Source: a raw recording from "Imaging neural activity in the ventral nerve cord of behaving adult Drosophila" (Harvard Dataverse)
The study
The authors open the dorsal thorax of adult flies to image nerve cord neurons by two-photon microscopy while the legs move freely on an air-supported ball.

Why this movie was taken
One of many trials collected to assess the functional properties of Moonwalker Descending Neurons (MDN split-GAL4, VT44845-DBD; VT50660-AD). Earlier activation experiments implicated them in walking control, but their native activity was unknown. Left: x-z cross-section of the neck connective; spots are cut axons, not individually identified, possibly including other axons. Cyan: GCaMP6s (calcium); red: tdTomato (activity-independent); white: both. Shifts or changes shared by both colours suggest tissue motion, which is uncorrected. Width 0.123 µm/px; depth scale unknown. Right: simultaneous infrared side view; yellow tint marks pixels that moved; black where video is missing (it covers 0.8-245.4 s). 300 frames, 0.821 s apart, 0-245.4 s; each left image averages 2 scans, each right image is one snapshot, so steps and walking direction are not resolved. Air puff at 228.7 s; otherwise spontaneous behaviour. No control group.

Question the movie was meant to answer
Does calcium in these axons change over the trial, and how do any changes relate to the fly's movements?

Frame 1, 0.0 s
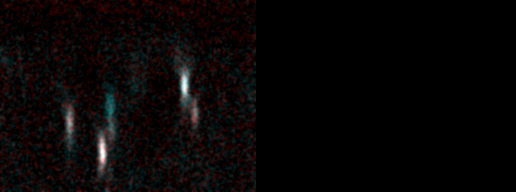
Moonwalker descending neurons carry commands from the brain to the leg circuits of the ventral nerve cord. In other work there are two pairs, with cell bodies in the brain and axons running through the neck connective, and activating them makes flies walk backward. Spikes travelling down such an axon open voltage-gated calcium channels, and GCaMP6s brightens as it binds the calcium that enters. Because this sensor is slow, with signals outlasting a spike burst by a second or more, it reports bouts of firing rather than single spikes or steps. tdTomato, insensitive to calcium, shows how much of each axon is in view. The trial asks whether these axons become active on their own and during which movements, with an air puff late on.

The connective holds about five labelled profiles, stretched in depth probably by the microscope's axial blur: one lone axon, a neighbouring group, and a close pair across the section. The upper axon of the pair and a faint profile in the group are relatively rich in GCaMP6s, while the others carry more tdTomato. This could reflect unequal expression or resting calcium as easily as firing, so one frame sets only a baseline. Behaviour is unknown, as side video has not begun.

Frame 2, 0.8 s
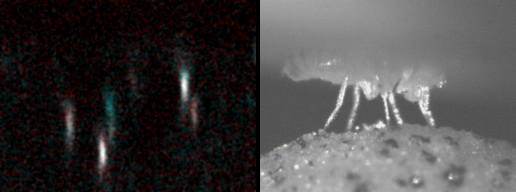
The fly appears to be standing on the ball, with several legs extended to its surface and almost no pixels marked as moving. In insects generally, such a posture is held by tonic firing of leg motor neurons, adjusted by load and joint-angle feedback within the nerve cord, so it need not require a walking command from the brain. One snapshot cannot separate a standing bout from a momentary pause between steps.

The axons show no convincing calcium response. The same profiles keep their places, and the GCaMP6s-rich axons remain so, with any slight dimming within the flicker between frames; a faint trace between the two groups is too weak to call another axon. This fits little change in firing during quiet stance, though GCaMP6s would also look steady if an axon were firing at a constant rate. Persistence of the unequal GCaMP6s-to-tdTomato balance makes a brief burst at the start less likely, while still leaving expression and resting calcium unresolved.

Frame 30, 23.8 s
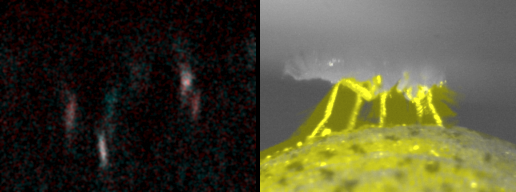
The fly switches from sustained standing to vigorous leg movement, and calcium in three axons falls just before it does. Its legs hold almost the same posture through about 22 s, so the earlier snapshot belonged to a standing bout rather than a pause between steps. By 23.8 s the legs are repositioned, one is sharply bent, and movement covers both legs and ball, consistent with the fly turning the ball. Leg motor neurons have probably gone from tonic support to phasic drive; whether this is walking, and in which direction, is unresolved.

While the fly stands, the lone and lower paired axons gain GCaMP6s slowly until about 18 s. From 20.5 to 22.2 s they lose it again, the upper paired axon more weakly, with tdTomato steady and the tissue in place. Firing therefore probably drops about two seconds before the legs stir at 23.0 s, so the loss is not simply caused by movement. At 23.8 s most profiles dim in both labels, so tissue motion adds to a further loss of GCaMP6s. No axon brightens at movement onset.

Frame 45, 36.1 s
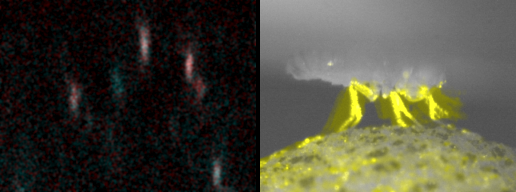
The fly keeps its legs working for this whole interval. At successive samples they alternate between extended and drawn-in, bent postures while the ball keeps moving. This fits ongoing stepping better than a brief postural adjustment, with nerve cord circuits probably driving the leg motor neurons rhythmically, though direction remains unresolved.

The connective moves with this effort. By 32.0 s the central trace appears as a distinct axon carrying both labels, and another enters deep at the far edge. The original arrangement returns at 34.5 s, then by 36.1 s both reappear while the strongly labelled axon of the group disappears. Both displaced moments coincide with drawn-in legs, so muscle contraction may be deforming the tissue. The central trace, earlier judged too weak, is thus probably a real axon.

At 27.1 s the lone axon and both paired axons regain GCaMP6s together with little change in tdTomato, and lose it again by 28.7 s, so a short burst during movement is likelier than displacement. From 33.7 to 35.3 s, with the tissue back near its original place, all three are tdTomato-dominated, their lowest balance yet. Firing is probably low through most of this movement, with no sustained rise that a slow sensor could merely have delayed.

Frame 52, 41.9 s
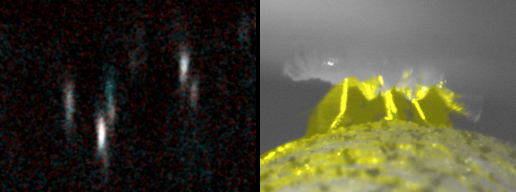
The fly pauses, then resumes vigorous stepping. The ball almost stops by 36.9 s, the legs keep shifting until 38.6 s, and at 39.4 to 40.2 s they stay planted beneath the body, probably with motor neurons back in tonic support. Movement returns at 41.0 s, and by 41.9 s the ball is moving again and one leg swings clear of it.

The connective settles as the fly stops. The group's strong axon returns at 36.9 s, nearly vanishes from 37.8 to 38.6 s with the legs still bent, then stays in view, even through the vigorous movement at 41.9 s. Tissue displacement therefore does not simply follow stepping vigour.

During the pause, the upper paired and lone axons regain GCaMP6s relative to tdTomato, and the lower paired axon follows by 41.0 s, just as the legs stir. After the low balance during the preceding movement, this hints that firing falls during walking, but the return of the original tissue position could restore the balance too. The shift precedes renewed movement and persists into it, so a gradual activity rise before walking is also possible; one pause cannot decide.

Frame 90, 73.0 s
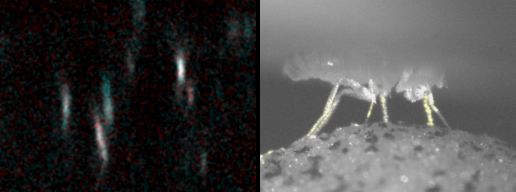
The fly walks on vigorously and then stops, and calcium in the lone axon and close pair falls and begins to recover long before the stop. At 46.8, 52.5, 57.5 and 62.4 s, with legs and ball moving, these axons are tdTomato-dominated. From about 63 s all three regain GCaMP6s with the ball in full motion, and by 66 s the upper paired axon's two labels are nearly even. The legs become still only at 73.0 s, when the lone axon gains further and the lower paired axon still lags.

Tissue position alone explains this poorly. At 52.5 s the axons lie much as at 41.9 s and the group's strong axon stays bright in both labels, yet the lone axon and pair have lost GCaMP6s. At 73.0 s the balance recovers although the deep far-edge axon shows the connective is still displaced.

Firing is thus low for much of this walking bout, but it climbs for about ten seconds before the fly stops. These cells may receive a signal that builds toward stopping, or a suppression that fades while the legs still work. The group's GCaMP6s-rich axon does not share the fall, so the change is selective.

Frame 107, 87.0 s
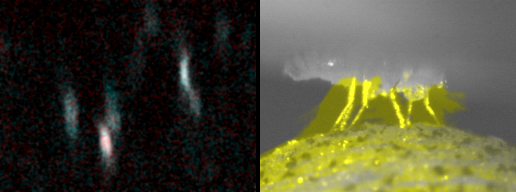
The fly holds a long stance, then bursts into vigorous leg movement, and calcium in the lone axon and both paired axons rises further while it stands. Within two seconds of stopping all three gain GCaMP6s, and from 75.5 to 80.4 s they are GCaMP6s-dominated without a matching tdTomato rise, so axial displacement is a poor explanation. This second, longer pause supports firing that is higher at rest than during walking. GCaMP6s eases by 84.5 s, mainly in the lone and upper paired axons, while the fly still stands, so the signal probably does not just encode stillness; a rebound after walking would also fit.

The group's strong axon brightens in both labels from 80.4 s, as one leg leaves view in a small adjustment and the deep far-edge axon fades. That suggests tissue resettling, because its balance hardly changes.

At 87.0 s, legs and ball are moving and the connective has shifted. The lone axon dims in both labels, but all three axons keep their balance toward GCaMP6s. Either firing has not yet fallen, or slow sensor decay hides the fall.

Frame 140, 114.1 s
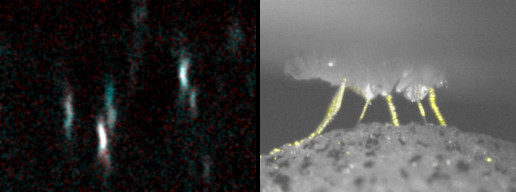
The fly walks through another bout and stops, and calcium in the lone axon and close pair falls and recovers again. All three axons keep their GCaMP6s excess until 88.7 s, more than two seconds after the legs begin to move, then lose it over about four seconds. Firing probably continues into the first steps before it drops, with slow sensor decay stretching the fall. By 91.9 s these axons are tdTomato-dominated, and they stay mostly low through 105.1 s apart from a partial return at 96.0 to 98.5 s, strongest in the pair. At 110.0 s all three gain briefly while the legs still move, slip back, and recover in the stance at 114.1 s.

Tissue position is a weak explanation: the group's strong axon is bright at both 91.9 and 114.1 s, and the deep far-edge axon is in view at both 100.1 and 114.1 s, yet the balance is opposite each time. The group's GCaMP6s-rich axon again keeps its signal.

A repeated, selective fall makes suppression during walking more convincing, probably through inhibition or lost excitation in the brain. Whether these axons are MDNs, and whether they help hold the fly still, remains open.

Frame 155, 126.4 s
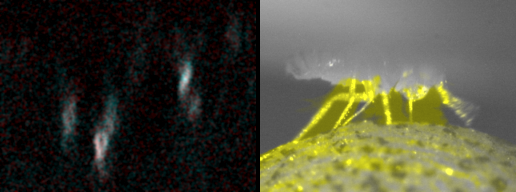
The fly stands still for about nine seconds and then walks vigorously again, and calcium in the lone axon and both paired axons follows the change. Their GCaMP6s rises sharply by 116.5 s with the legs locked in place, and stays high through 119.8 s. In the lone axon it climbs roughly threefold relative to tdTomato from just before the stop. tdTomato is nearly steady, and the group's strong axon keeps its place and balance from 114.1 s, so this looks like real firing rather than displacement. All three axons rise together, as in the previous stance but further, which suggests a shared signal. Common brain input is one source; in other work the four MDNs are also coupled by gap junctions and fire synchronously (PMC13001486).

By 122.3 s the signal eases in the lone axon and lower paired axon while the fly still stands, again fitting a rebound that fades.

At 124.8 s, with legs and ball moving, most axons dim and smear in both labels, so tissue motion contributes. By 126.4 s, however, the three axons have also lost much of their GCaMP6s excess. This third cycle strengthens the link between stopping and activity, but cannot show that these axons cause stopping.

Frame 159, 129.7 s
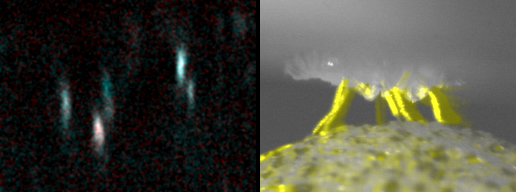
The lone axon and both paired axons regain some calcium while the fly is still moving, breaking the simple pattern of quiet axons during walking and active axons at rest. The legs take a new posture at every sampled moment, one sharply bent at 128.0 s, and the ball is still turning. From 127.2 s the legs sweep through a smaller area than at the start of this bout, so the manner of stepping has probably changed. GCaMP6s meanwhile returns, most clearly in the upper paired axon, and by 129.7 s all three favour it again, though the lone and lower paired axons stay well below the level of the last stance.

The connective shifts meanwhile: the central axon enters and the group's strong axon drops out at 128.0 s, then the original arrangement largely returns. At 129.7 s the balance favours GCaMP6s more than at 126.4 s in a similar arrangement, and tdTomato has not risen to match, so displacement alone is a poor explanation. The fall at 126.4 s may have been partly motion, so this could also be calcium that never fully cleared.

These cells may fire during some leg movements, such as turning, slowing or backward steps.

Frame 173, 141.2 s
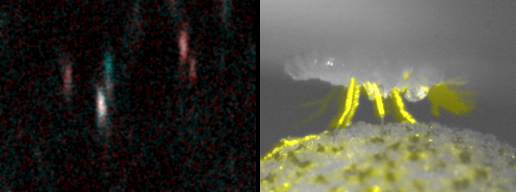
Calcium in the lone axon and both paired axons falls again while the fly keeps moving, so the preceding rise was a transient within movement. The paired axons lose part of their excess by 130.5 s, but all three still favour GCaMP6s at 133.0 s. They then fall steadily, and from 136 to 141.2 s they are tdTomato-dominated. Firing probably persists in some degree to about 133 s, nine seconds into the walking bout, before it stops and calcium clears.

The legs take new postures at every sampled moment, and none shows a still stance, so the rise did not lead to a stop that can be seen, though a very brief pause could be missed. The stepping keeps its smaller leg sweeps after calcium has fallen, so that manner of stepping alone does not recruit these axons.

The connective is displaced, with the axons appearing doubled at 135.4 s, probably by movement between averaged scans. Yet the central axon is in view at both 131.3 and 139.5 s with opposite balances in the three axons, while the group's GCaMP6s-rich axon keeps its signal. Low activity thus still accompanies most vigorous movement, and the trigger for the exception remains unknown.

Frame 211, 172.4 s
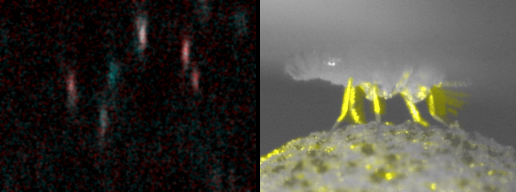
The fly keeps walking, stands for about six seconds and walks again, but calcium barely follows this stop. The legs take new postures from 146.1 to 161.7 s, and the lone axon and close pair stay tdTomato-dominated throughout. This prolonged low state suggests that the activity near 129 s was an exception within walking.

Legs and ball are still from 165.0 to 170.8 s. The upper paired axon climbs out of its deep low as the fly stops, reaches a plateau by 165.8 s, and still carries more tdTomato than GCaMP6s. The lone axon gains only slightly and the lower paired axon inconsistently. All three slip back by 170.8 s, before the legs move again. The group's strong axon keeps much the same place and balance, making displacement a weak explanation. In the stance at 114 to 117 s all three rose strongly within three seconds, so the small response here is not for lack of time. Stillness alone is therefore not enough to activate these axons, and input to them is not fully shared.

By 172.4 s the legs are moving and the upper paired axon has lost most of its gain. Displacement may contribute here: the central axon enters strongly as the group's strong axon fades in both labels.

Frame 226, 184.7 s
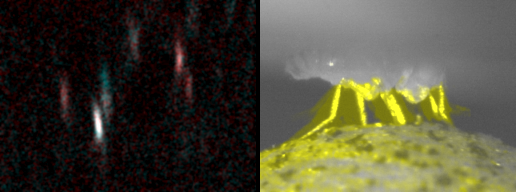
The fly keeps walking, and calcium in the lone axon and close pair stays low for the whole bout. The legs take a new posture at each sampled moment, and the ball is streaked at 182.2 and 184.7 s, yet the three axons remain tdTomato-dominated. More vigorous movement therefore does not recruit them. After the gain during the last pause, the upper paired axon does not brighten again.

The connective alternates between two arrangements. The central axon is strong at 172.4, 174.0 and 182.2 s, while the group's strong axon dominates at 176.5, 178.9 and 184.7 s. Leg or body muscles pulling on the tissue are a probable cause. The three axons stay low in both arrangements, so displacement contributed less to the upper paired axon's loss at 172.4 s than I allowed.

The group's strong axon returns in both labels, which reflects position rather than clear firing. This supports sustained low activity during walking, probably from inhibition or weak excitatory input in the brain, though backward stepping remains untested.

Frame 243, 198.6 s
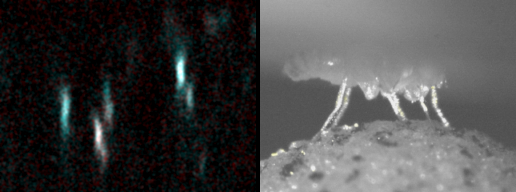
The fly ends a long walking bout and stands, and the lone axon and both paired axons become active together again. The upper paired axon starts first. From about 188 to 192 s it climbs until its two labels are nearly even, then holds most of that gain, while legs and ball move vigorously and the lone and lower paired axons stay mostly tdTomato-dominated. At 196.2 s the upper axon clearly favours GCaMP6s and the others begin to follow. By 198.6 s the legs and ball are still and all three axons are strongly GCaMP6s-dominated.

The group's strong axon holds much the same place and balance at 196.2 and 198.6 s, so displacement cannot explain this selective rise. The upper paired axon was also the only one to respond clearly in the stance near 167 s. It may receive input earlier, need less input, or simply report calcium more sensitively.

At 196.2 s movement still covers nearly the whole visible ball, and it subsides only over the next two samples. The shared rise therefore begins just before the stop, and the upper axon's rise about nine seconds before it. That fits either a signal that builds toward stopping or release from suppression before walking ends.

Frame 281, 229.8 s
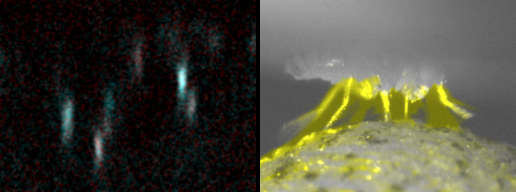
The fly stands, grooms with its hind legs and stands again, and the lone axon and both paired axons keep strong calcium signals for about 15 s, far longer than slow sensor decay could sustain. From about 206 to 213 s the hind legs leave the ball and repeatedly sweep, cross and rub beneath the abdomen while the other legs stay planted and the ball hardly moves. All three axons remain strongly GCaMP6s-dominated throughout. Vigorous leg work by itself therefore does not quiet them; low activity seems tied to whole-body walking. The long plateau also makes a brief rebound a less complete explanation.

From about 215 s GCaMP6s eases in all three, most in the lone and lower paired axons, while tdTomato changes little in those two, so firing probably adapts before the puff. The hind legs lift again briefly at 222 s.

About a second after the puff, at 229.8 s, legs and ball move vigorously. The upper paired axon brightens by about a quarter in GCaMP6s with no rise in tdTomato and stays up at 230 s; the lone axon gains only slightly and the lower paired axon hardly at all. A small puff-evoked response is possible, though movement begins at the same moment.

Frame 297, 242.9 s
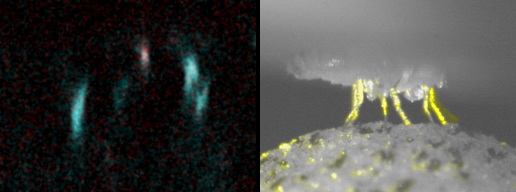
The fly walks after the puff, slows, moves again and nearly stops, and calcium in the lone axon and both paired axons drops and then returns. By 232.3 to 233.9 s, with legs and ball moving vigorously, the upper paired axon has lost its GCaMP6s excess too, so its rise after the puff lasted only about two seconds.

From 235.6 s, as the ball slows, GCaMP6s returns, and by 238.1 s it is strong in all three axons although the fly is walking vigorously again. It stays high from 238.1 to 241.4 s without the steady decay seen just after the puff, so firing probably continues during this movement. Walking and high activity can thus coexist for several seconds. At 242.9 s all three are strongly GCaMP6s-dominated as the fly nearly stops, this time with its legs drawn in, so the activity does not require an extended stance.

The connective is displaced and the group's strong axon drops out, but the central axon stays tdTomato-dominated, arguing against a general shift toward GCaMP6s. The puff is thus followed first by the usual low activity during walking, then by an exception to it. Causation, axon identity and backward stepping remain unresolved.

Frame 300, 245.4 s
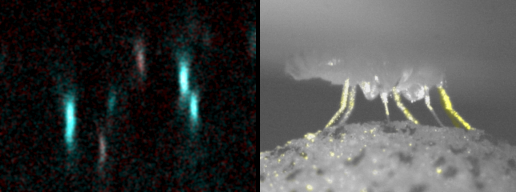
The fly makes a last series of small movements and then stands, while the lone axon and both paired axons keep strong calcium signals. At 243.8 s the drawn-in legs and parts of the ball are still moving, though far less than in walking, so the near-stop at 242.9 s was not yet a full stop. By 244.6 s legs at one end sweep outward, and at 245.4 s the legs are planted in an extended stance.

The GCaMP6s balance holds or climbs from 242.9 to 245.4 s, and the signal is brightest in the final stance. Less smearing of the tissue sharpens the axons, but the central axon stays tdTomato-dominated without brightening, so firing has probably continued or risen rather than decayed.

Across the trial, calcium in these three axons changes together. It is mostly low during sustained walking and often high around stops, but it stayed low in the stance near 167 s and high during movement near 129 s and from 238 to 241 s. This suggests a shared signal, loosely tied to stopping, but not that it causes the stop. Axon identity and any role in backward walking remain untested.

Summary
Descending axons carry brain commands through the neck to leg circuits in the nerve cord, and firing in them admits calcium that GCaMP6s reports over seconds. The fly alternated between standing and leg movement, mostly vigorous walking. The lone axon and close pair changed together (pairwise correlation above 0.9). Calcium was low during most walking (46-62, 92-109 with a partial return at 96-98, 136-164 and 172-188 s) and high around several stops (74-86, 114-124, 197-229 and 236-245 s). It stayed high while the fly groomed with its hind legs (206-213 s), so low activity goes with walking rather than with leg work. The timing was loose. Calcium fell about two seconds before the first walk, outlasted the onset of the second long one, and began rising up to ten seconds before stops. After the puff (228.7 s) the upper paired axon brightened briefly, then all three fell as the fly walked. tdTomato stayed fairly steady in these axons although the connective shifted, so displacement does not explain the changes. The likeliest account is a signal shared in the brain, by common input or by the gap junctions that couple MDNs in other work (PMC13001486), that is often low during walking.

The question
Yes, calcium in three of the axons changes over the trial, and it is moderately inverse to ball movement (correlation about -0.5). The best comparison is 113-117 s: as the fly stops, GCaMP6s in the lone axon rises about threefold relative to tdTomato, which stays nearly steady. The relation is not a rule. Calcium was only moderate in the first stance (0.8-22 s), stayed low through a six-second stance (165-171 s), and was high during movement near 129 and 238-241 s. In two other flies of this dataset the labelled axons also varied together, but their link to ball movement was weak in one and absent in the other. Cause, MDN identity and any link to backward walking are unresolved.

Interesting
First, calcium often starts to rise before the fly stops (63 and 188-196 s), and the upper paired axon can lead (188-196 s) or respond almost alone (165-171 s). It may receive earlier input or hold a more sensitive sensor. The lead is moderately certain, its cause unknown. Faster imaging with voltage recording from identified cells would separate these.

Second, activity was high during standing and hind-leg grooming. In other work adult MDNs contact Pair1 neurons, whose activation arrests forward walking but spares grooming movements (PMC8298091). If these axons are MDNs, they could help hold walking off in this way. I am sure of the grooming, not of the mechanism. Silencing identified MDNs would test it.

Third, the change is selective, and it has exceptions during walking. The group's faint GCaMP6s-rich axon keeps its signal, perhaps because it is another cell type. The activity near 129 and 238-241 s may mark turning, slowing or backward steps. I am fairly sure these episodes were neural, but not of their trigger. Continuous ball tracking would show what the fly did.

